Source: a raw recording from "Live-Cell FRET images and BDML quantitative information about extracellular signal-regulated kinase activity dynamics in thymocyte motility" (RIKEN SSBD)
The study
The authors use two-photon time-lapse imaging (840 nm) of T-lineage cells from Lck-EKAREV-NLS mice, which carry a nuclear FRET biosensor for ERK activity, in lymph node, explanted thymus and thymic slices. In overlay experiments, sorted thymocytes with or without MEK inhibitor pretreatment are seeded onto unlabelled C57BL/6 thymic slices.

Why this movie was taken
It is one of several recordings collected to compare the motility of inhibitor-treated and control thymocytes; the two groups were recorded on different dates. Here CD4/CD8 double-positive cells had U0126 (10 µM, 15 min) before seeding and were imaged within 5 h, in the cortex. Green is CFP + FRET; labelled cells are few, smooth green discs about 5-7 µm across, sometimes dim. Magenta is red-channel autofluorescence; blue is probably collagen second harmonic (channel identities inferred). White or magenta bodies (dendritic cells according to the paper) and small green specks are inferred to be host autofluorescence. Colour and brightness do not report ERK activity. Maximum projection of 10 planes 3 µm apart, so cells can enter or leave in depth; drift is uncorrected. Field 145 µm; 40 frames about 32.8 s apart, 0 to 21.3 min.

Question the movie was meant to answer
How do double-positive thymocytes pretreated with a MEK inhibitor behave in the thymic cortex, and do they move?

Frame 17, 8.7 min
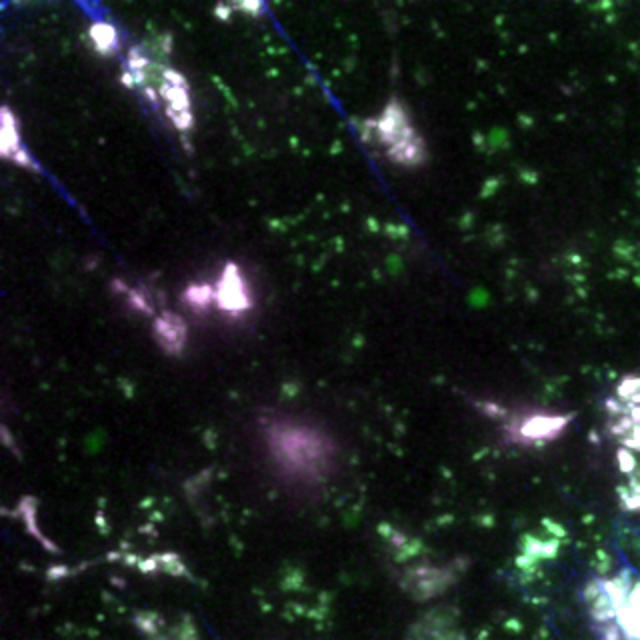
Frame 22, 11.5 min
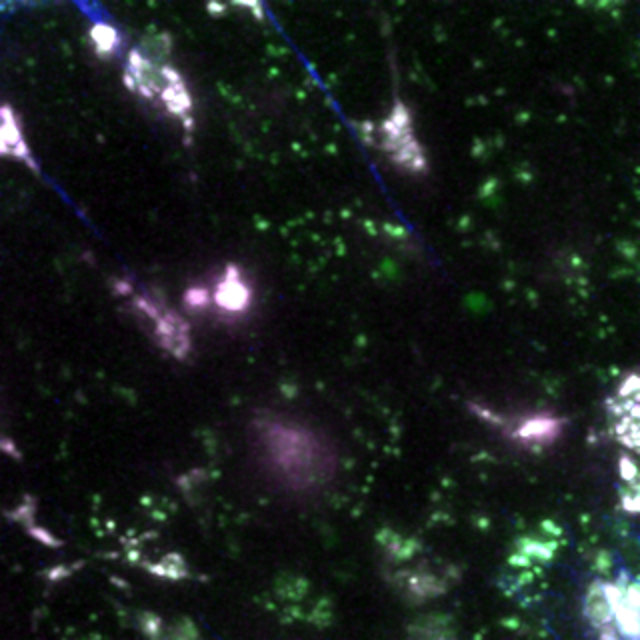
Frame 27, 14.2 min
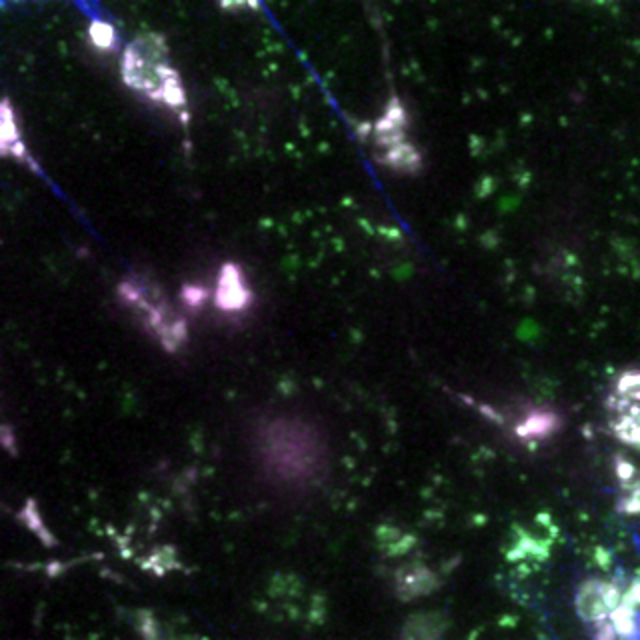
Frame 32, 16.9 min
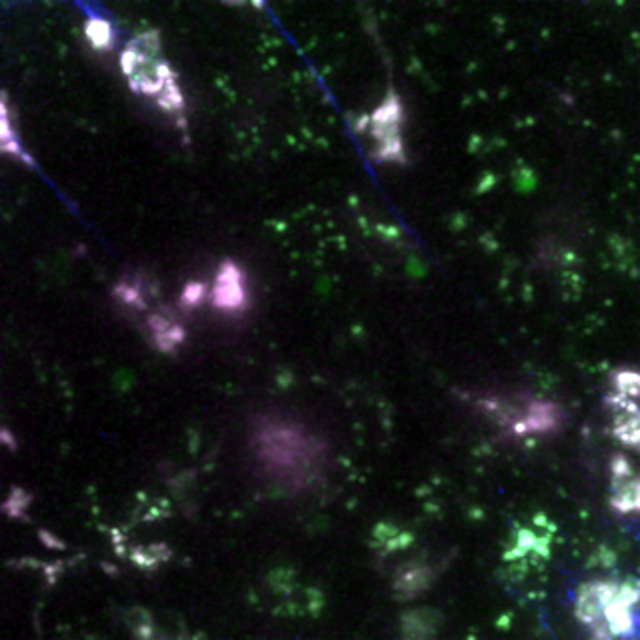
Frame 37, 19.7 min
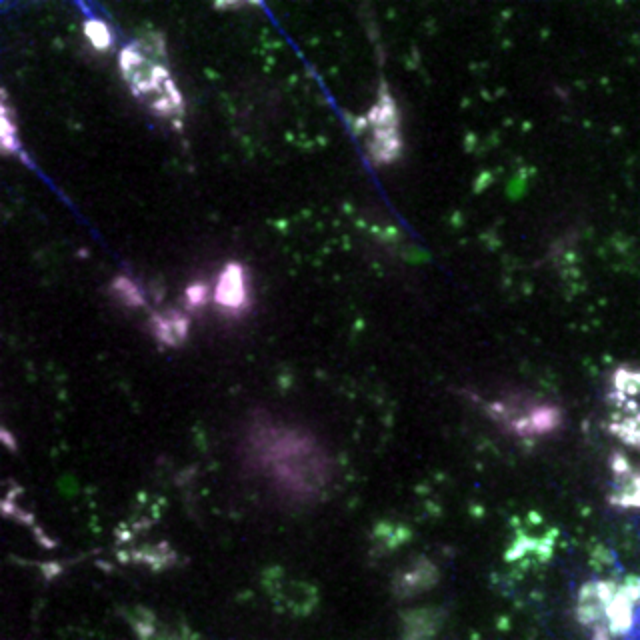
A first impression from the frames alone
One short corridor appears to be used twice, in opposite directions. Seen: a dim thymocyte appears at 8.2 min, crawls nearly straight toward the open cortex and is lost after 9.8 min. At 13.7 min a thymocyte becomes visible within a few micrometres of where that one vanished. It lingers there, then runs from 16.9 to 19.7 min back along nearly the same line, ending close to where the first cell appeared. The notes treat these as unrelated arrivals. Inference: one cell may have dipped below the stack, turned and come back, or two cells may share a low-resistance track such as an epithelial process, matrix strand or gap between resident thymocytes. If it is one cell, the run was a return trip and not a newly directed exit, which weakens the positive-selection reading.

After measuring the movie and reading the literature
A thymocyte may have wandered out and back
In one place in one movie, two short sightings of a faint developing T cell partly overlap in opposite directions; this could be one wandering cell that briefly left the imaged depth and came back, but that is untested, and nothing shows a special track in the tissue.

Two things should be said first. This is one pair of sightings in one movie, and whether they are the same cell cannot be tested from a projection.

In the lower left a faint labelled thymocyte is visible for four frames (16-19). It moves 15.7 um almost straight toward the open cortex at about 10 um/min and is lost. For six frames no disc is found there, although the same filter finds it before and after. At frame 26 a similar disc appears 4.0 um from the point of loss. Both are smooth and nearly free of red, and drift is about 1 um.

The geometry was overstated. The second cell first moves a further 7.2 um outward, then turns 162 degrees in view and runs back at 9.6 um/min. The paths lie within about 2-4 um only in the middle; the ends are 8-9 um apart and the overall directions differ by 18 degrees. The reader's refutation test, a difference above a cell width, is met at the ends and not in the middle. The run does not stop where the first began: at frame 39 the cell is 14 um away beside a pale host body.

A corridor is not needed. Rotating the second run about its turning point gives as close an overlap in 8-9% of orientations, and a random nearby start in 12%. No fibre or red process is visible along the shared stretch, but epithelium is unlabelled.

I prefer one cell that slipped past the edge of the stack and returned, at about 55%. For this pair, a new arrival so close is unlikely (0.2-1%). Against it, over plausible numbers of losses and arrivals the chance is 2.7-10%, a third cell was lost nearby earlier, and a bright cell elsewhere did not come back after its loss: 1 of 3 followed losses shows a return. Two different cells stay at about 33%.

The maximum projection could itself create the overlap, because paths at different depths fall on one line, and it makes cells vanish at the stack edges. It could not create the visible turn in the plane. No averaging or excerpting is involved in the tracks.

Other movies give no usable test. The nearest paper is the source, PMC6277225, which already states that overlaid thymocytes 'randomly changed direction among thymic DCs'; repeat visiting in lymph node is in PMC4798282. What is left is an anecdote. Its use is as a caution: the late run follows a reversal and is poor evidence of a directed exit.

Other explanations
(a) Two different thymocytes crossing the same area by chance, about 33%. For: c0 shows that another sighting lay nearby; c1 and c2 are never seen together; field-wide chance of so close a reappearance is 3-10%, and of the overlap given the start 8-12%. Against: 4 um from the loss for this pair, same outward direction.
(b) A shared physical track used by one or two cells, about 10%. For: mid-path overlap within about 2-4 um and parallel directions there (65 against 58 deg). Against: ends 8-9 um apart, 18-degree overall difference, no visible blue or red line along the shared stretch, overlap not better than chance given the start. Unlabelled epithelium cannot be seen, so it is untested.
(c) Host granule or drift artefact making the sightings, about 2%. Against: smooth red-free discs travelling 15-30 um past fixed specks, drift about 1 um.
Positive selection: neither supported nor excluded. The run follows a reversal, so it is poor evidence for a newly directed exit.

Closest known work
PMC6277225, passages opened: same experiment, already reports random direction changes of overlaid thymocytes. Left over: only this single possible exit and return, which it does not mention in those passages.
PMC4798282, passages opened: naive T cells in lymph node visit 'hotspots' (20 um cubes) more often than a random-walk null, in 37 of 41 fields. Same idea of repeated visits against a null; differs in tissue, cell type, track numbers, and spots rather than retraced lines.
PMC10243635, opened for backtracking terms with no match, abstract read: T cell exploration on the lymph node conduit network; a known kind for the track reading, not thymic cortex.
PMC4865483, abstract only: stromal and dendritic cell control of T cell movement in lymph node.

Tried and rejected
Drift as the source of the overlap: about 1 um, rejected. Hidden cell in frames 20-25: none found, with the known discs as positive control. Brightness or size as identity: uninformative. Corridor by rotation and random placement: not significant given the start. Arrival near a loss by chance: 0.2% for one pair, 2.7-10% over plausible event counts; the event counts are assumed, since the moving-disc detector gave 54 tracks, mostly host granules by eye. Automatic tracking and time-coded trails in five movies: unreliable, not used as negatives; the linker's 7-frame displacement figures came from split tracks and are not relied on. c0 as the same cell: undecidable. A general exit-and-return habit: 1 of 3 followed losses, so not claimed.

